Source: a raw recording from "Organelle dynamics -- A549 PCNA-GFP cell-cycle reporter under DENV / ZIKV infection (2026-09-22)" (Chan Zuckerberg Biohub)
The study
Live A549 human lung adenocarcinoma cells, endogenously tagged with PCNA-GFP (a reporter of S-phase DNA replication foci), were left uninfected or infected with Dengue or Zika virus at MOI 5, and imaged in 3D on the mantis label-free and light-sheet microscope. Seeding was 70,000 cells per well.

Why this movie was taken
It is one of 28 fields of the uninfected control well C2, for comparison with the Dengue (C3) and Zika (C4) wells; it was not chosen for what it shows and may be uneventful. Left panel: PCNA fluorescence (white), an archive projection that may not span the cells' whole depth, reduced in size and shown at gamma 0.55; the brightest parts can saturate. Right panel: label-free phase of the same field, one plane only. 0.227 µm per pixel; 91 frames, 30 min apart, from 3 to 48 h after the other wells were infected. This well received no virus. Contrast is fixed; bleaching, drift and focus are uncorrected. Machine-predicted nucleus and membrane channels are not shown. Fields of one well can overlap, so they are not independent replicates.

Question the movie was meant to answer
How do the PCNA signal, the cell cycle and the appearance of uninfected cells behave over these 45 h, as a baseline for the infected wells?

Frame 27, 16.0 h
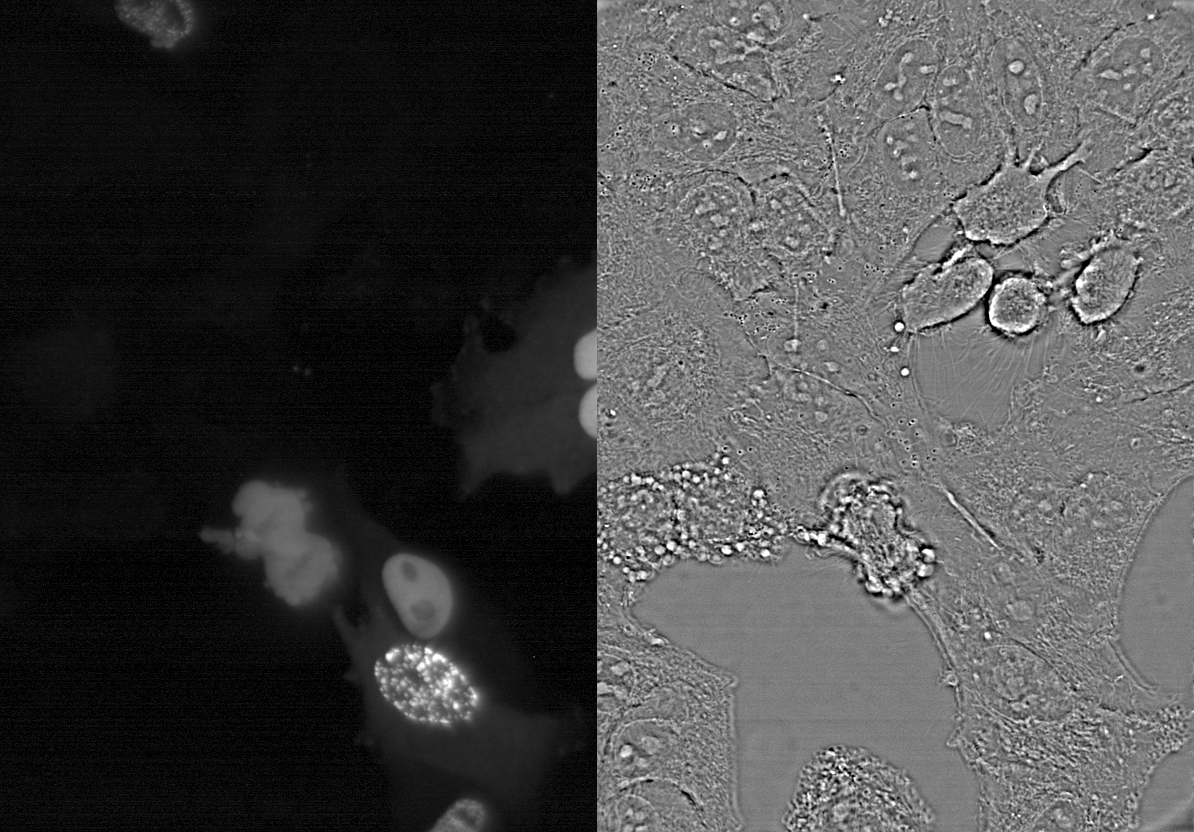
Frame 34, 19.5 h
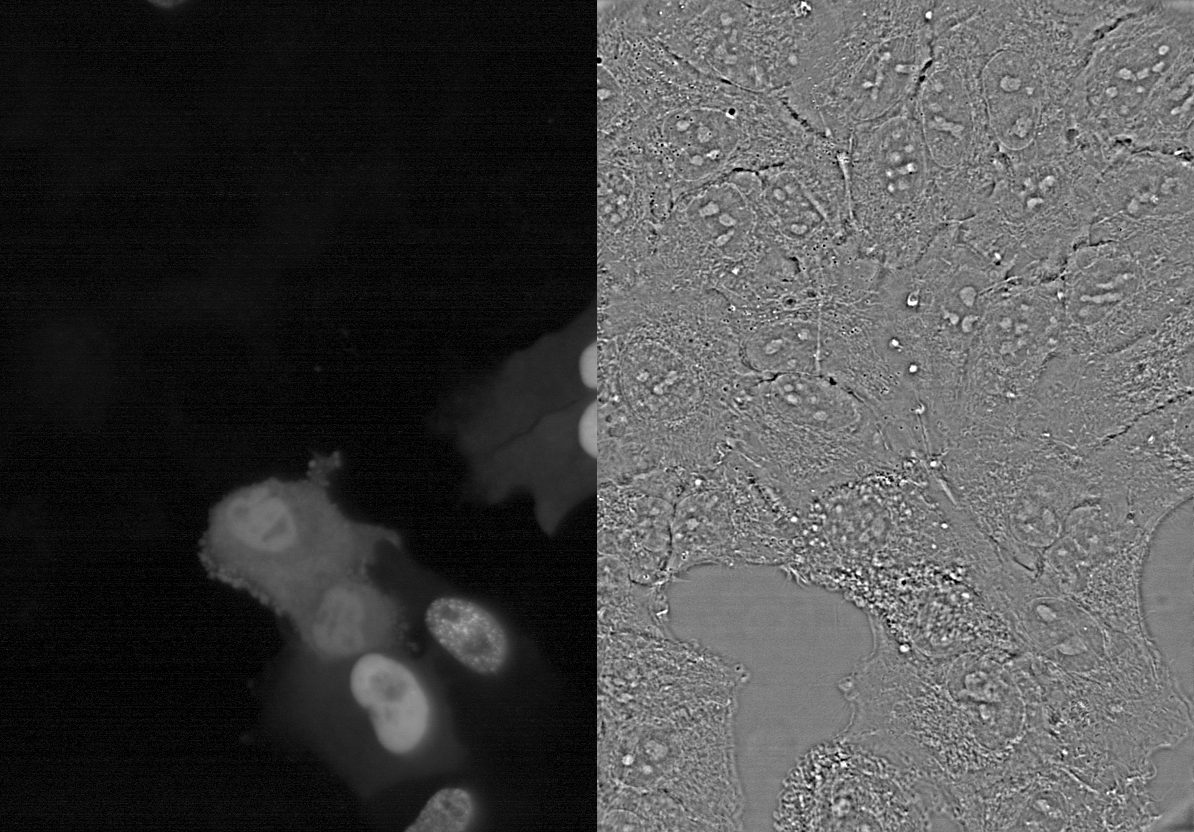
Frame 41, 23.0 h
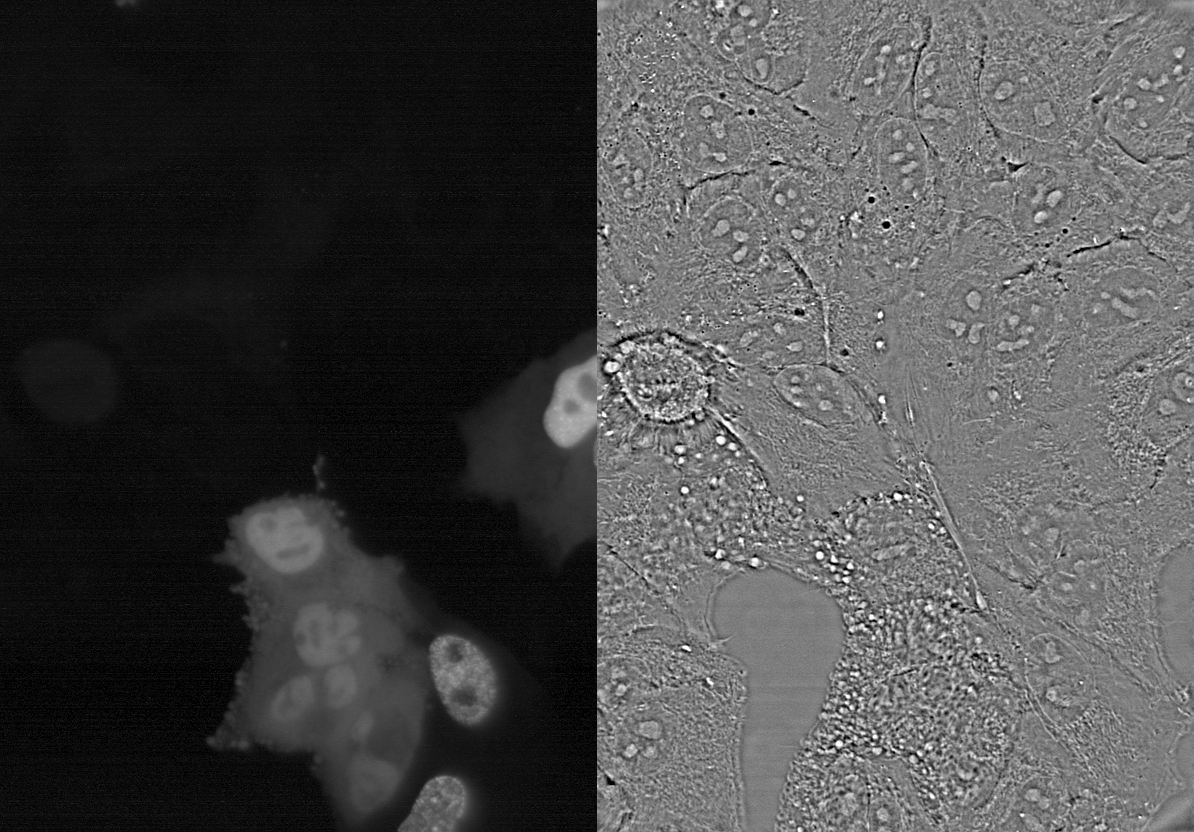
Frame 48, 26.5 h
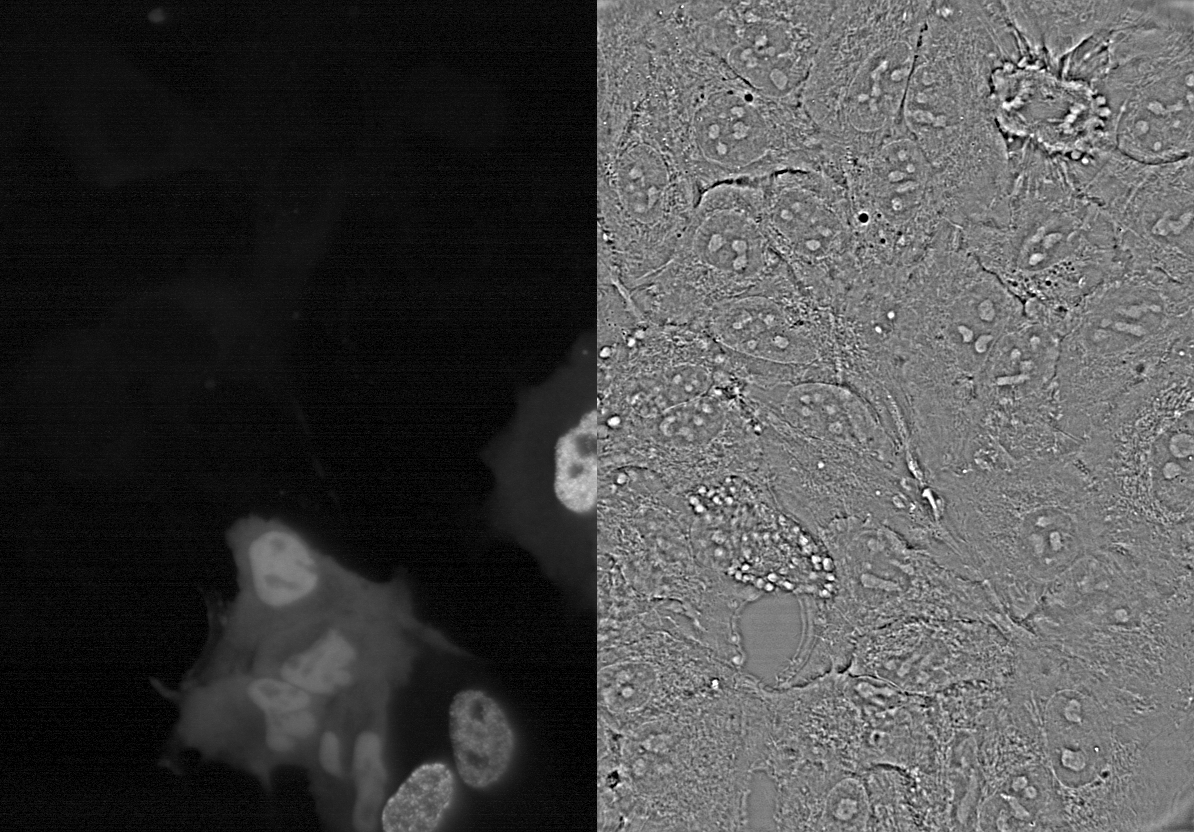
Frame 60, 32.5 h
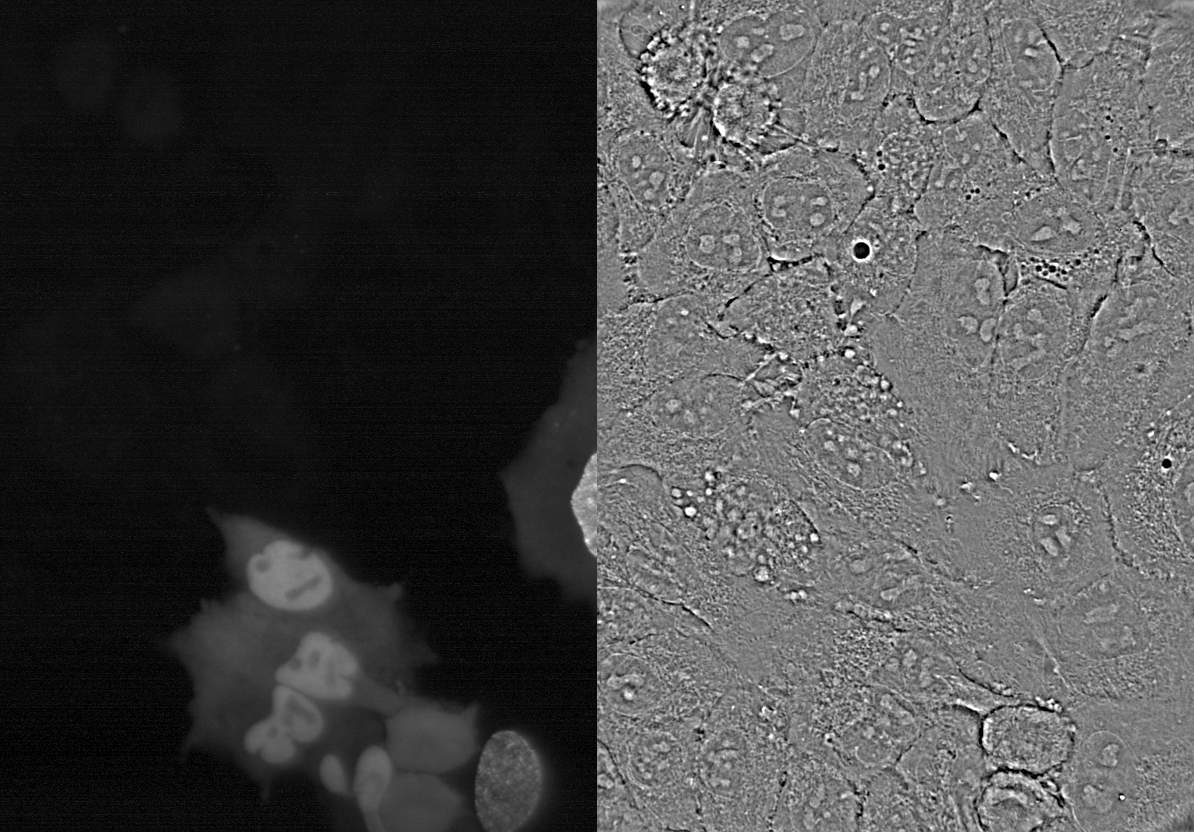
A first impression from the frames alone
Daughters of two replicating mothers stay out of S phase for about 26-32 h, while a later-born daughter replicates about 10 h after birth. Frames: no replication foci appear in the daughters born at about 16 h and 21-22 h while they are in view. A cell born at 32.5 h in the same crowded cluster has foci by 43.0 h. Crowding alone therefore does not explain the block. Inference: long G1 or p21-type arrest, inherited from replication damage, faulty mitosis or light dose in the mothers. It matters because this is the uninfected baseline for virus-induced arrest.

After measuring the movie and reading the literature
Some daughter cells wait over a day
In an uninfected field of lung cancer cells, all four daughters of two mother cells showed no DNA replication for the 26 to 32 hours left in the film, although all 16 comparable daughters timed in three other fields began within about 26 hours; the pattern fits the spontaneous resting state already described in this cell line, but its cause was not tested.

The cause is untested: no marker of p21, p53 or DNA damage was filmed, and the infected wells were not opened. What was seen is firm. A lobed cell finishes replicating and divides at 16.0 h; both daughters stay free of replication foci for the remaining 32 h. Its elongated neighbour divides at 21.5 h, and both daughters are silent for 26.5 h. A third mother divides at 32.5 h; one daughter replicates ten hours later, but her sister had not done so after 15.5 h. The contrast therefore rests on one cell. A foci index finds that cell (peak 0.15) against medians of 0.03-0.05; one silent nucleus spikes to 0.08, but enlarged it is smooth. Projection could hide foci outside its depth, yet neighbouring nuclei show theirs in the same frames.

Four other control fields show how broad the wait is. Of 16 daughters with known birth and long follow-up, 12 in two fields entered S phase within 5.5-11.5 h, and four in a third took about 15-25.5 h. None stayed silent as long as the four here, so these are extreme. But long silence is not unique: a cell in field 0140 was silent for all 45 h, and an ordinary-looking cell in 0047 was silent for at least 31.5 h before replicating normally. In that one cell the state was reversible; in the four it cannot be told.

Three of the four silent nuclei are multilobed or in pieces, which suggests imperfect division. Yet the fourth is ordinary, and lobed daughters in 0064 replicate within 5.5-10.5 h. Rounding was brief at 30 min sampling, so prolonged mitosis is unlikely. Damage inherited from the mother is plausible, but being a replicating mother is no evidence, since every mother replicates. A light or crowding effect is not excluded: fewer late-born daughters than early-born reached S phase by 12 h (4 of 13 against 12 of 20), confounded by field. The promptly replicating late daughter argues against either as sole cause.

The kind of behaviour is in print. A549 with tagged PCNA has a prolonged, p21-dependent G0/G1-like state, with about 21% of cells lowering CDK2 after division (PMC11876327). In RPE1, sisters often arrest together (PMC5364389). What may be left is clustering: ten mothers group by field (p = 0.02 without this movie; post hoc), and within fields sister similarity is weak (p = 0.08).

For comparison with infected wells, the lesson is modest: six daughters from one field cannot serve as a baseline for G1 length.

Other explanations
1. Faulty mitosis or misshapen nucleus causes the arrest. For: 3 of 4 silent nuclei are malformed, as is the 45 h silent cell in 0140. Against: A1 is ordinary; in 0064, lobed daughters enter S at 5.5-10.5 h; in 0084 a grossly malformed nucleus carries foci for over 20 h, a weak counterexample because it later collapses. Contributor about 40%, sole cause about 10%. Needs segregation and p53 markers.
2. Replication damage in these mothers. For: both sisters share the fate, as in published twin arrest; sister G1 lengths are closer than random pairs (p = 0.0001), but within fields only p = 0.08. Against: every cycling mother replicates; A and B show an ordinary fine-to-coarse sequence. About 30%, untested.
3. Light dose. For: 4 of 13 late-born against 12 of 20 early-born daughters reached S by 12 h among those followed at least 12 h, the direction a dose effect predicts; births in different fields and lineages confound it. Against: C1, born after more exposure, replicates at 10 h; early-born cells range from 5.5 to 25.5 h. About 15%; needs a low-light well.
4. Crowding. For: tight cluster, filling monolayer, same late-born trend. Against: C1 replicates touching A2; unlabelled neighbours keep dividing. Sole cause about 7%.
5. Missed foci through projection or focus: about 3%.
6. G2 rather than G1: below 3%, since all were just born.
Rivals 1-4 can combine.

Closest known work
NEAREST: PMC11876327 (opened, passages read). Same: A549, endogenously tagged PCNA, time-lapse, unperturbed growth. About 21% of A549 cells lower CDK2 after mitosis in a p21-dependent way; p21 knockout shortens G1 mainly by removing cells in a prolonged G0/G1-like state. The Fig. 4d caption plots individual phase lengths, so it probably shows this spread (figure not seen). Different: mRuby tag; no lineage or field clustering in the passages read.
PMC5364389 (opened, passages read): RPE1. G1 over 600 min in 21% of cells; both sisters arrest in 16% of divisions, one in 14%; tied to S-phase damage. Same: the twin (A, B) pattern, and perhaps the single (C) pattern. Different: cell type, p21 measured.
PMC5464964 (opened, passages read): PCNA as all-in-one reporter; its loss marks exit.
Abstracts only: PMC10359942, PMC8703172, PMC11821534, PMC10589155.
LEFT AS NEW: only a hint that long G1 clusters by field or family, unproven.

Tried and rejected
Automatic segmentation split lobed nuclei and took in cytoplasm, so hand anchors with a fixed disc were used. A foci-index threshold alone does not fully separate B1 from C1, so enlarged frames were inspected. Birth time against G1 was not settled: late births are censored and confounded by field, and the trend goes towards a light or crowding effect. Shape as sole predictor was rejected. Cells at field edges, including a top-edge family in 0084, were left out of the table; some late-cluster assignments in 0064 and pairings in 0140 are uncertain. Kaplan-Meier median about 15 h with main and 11.5 h without, by hand table of non-independent cells.

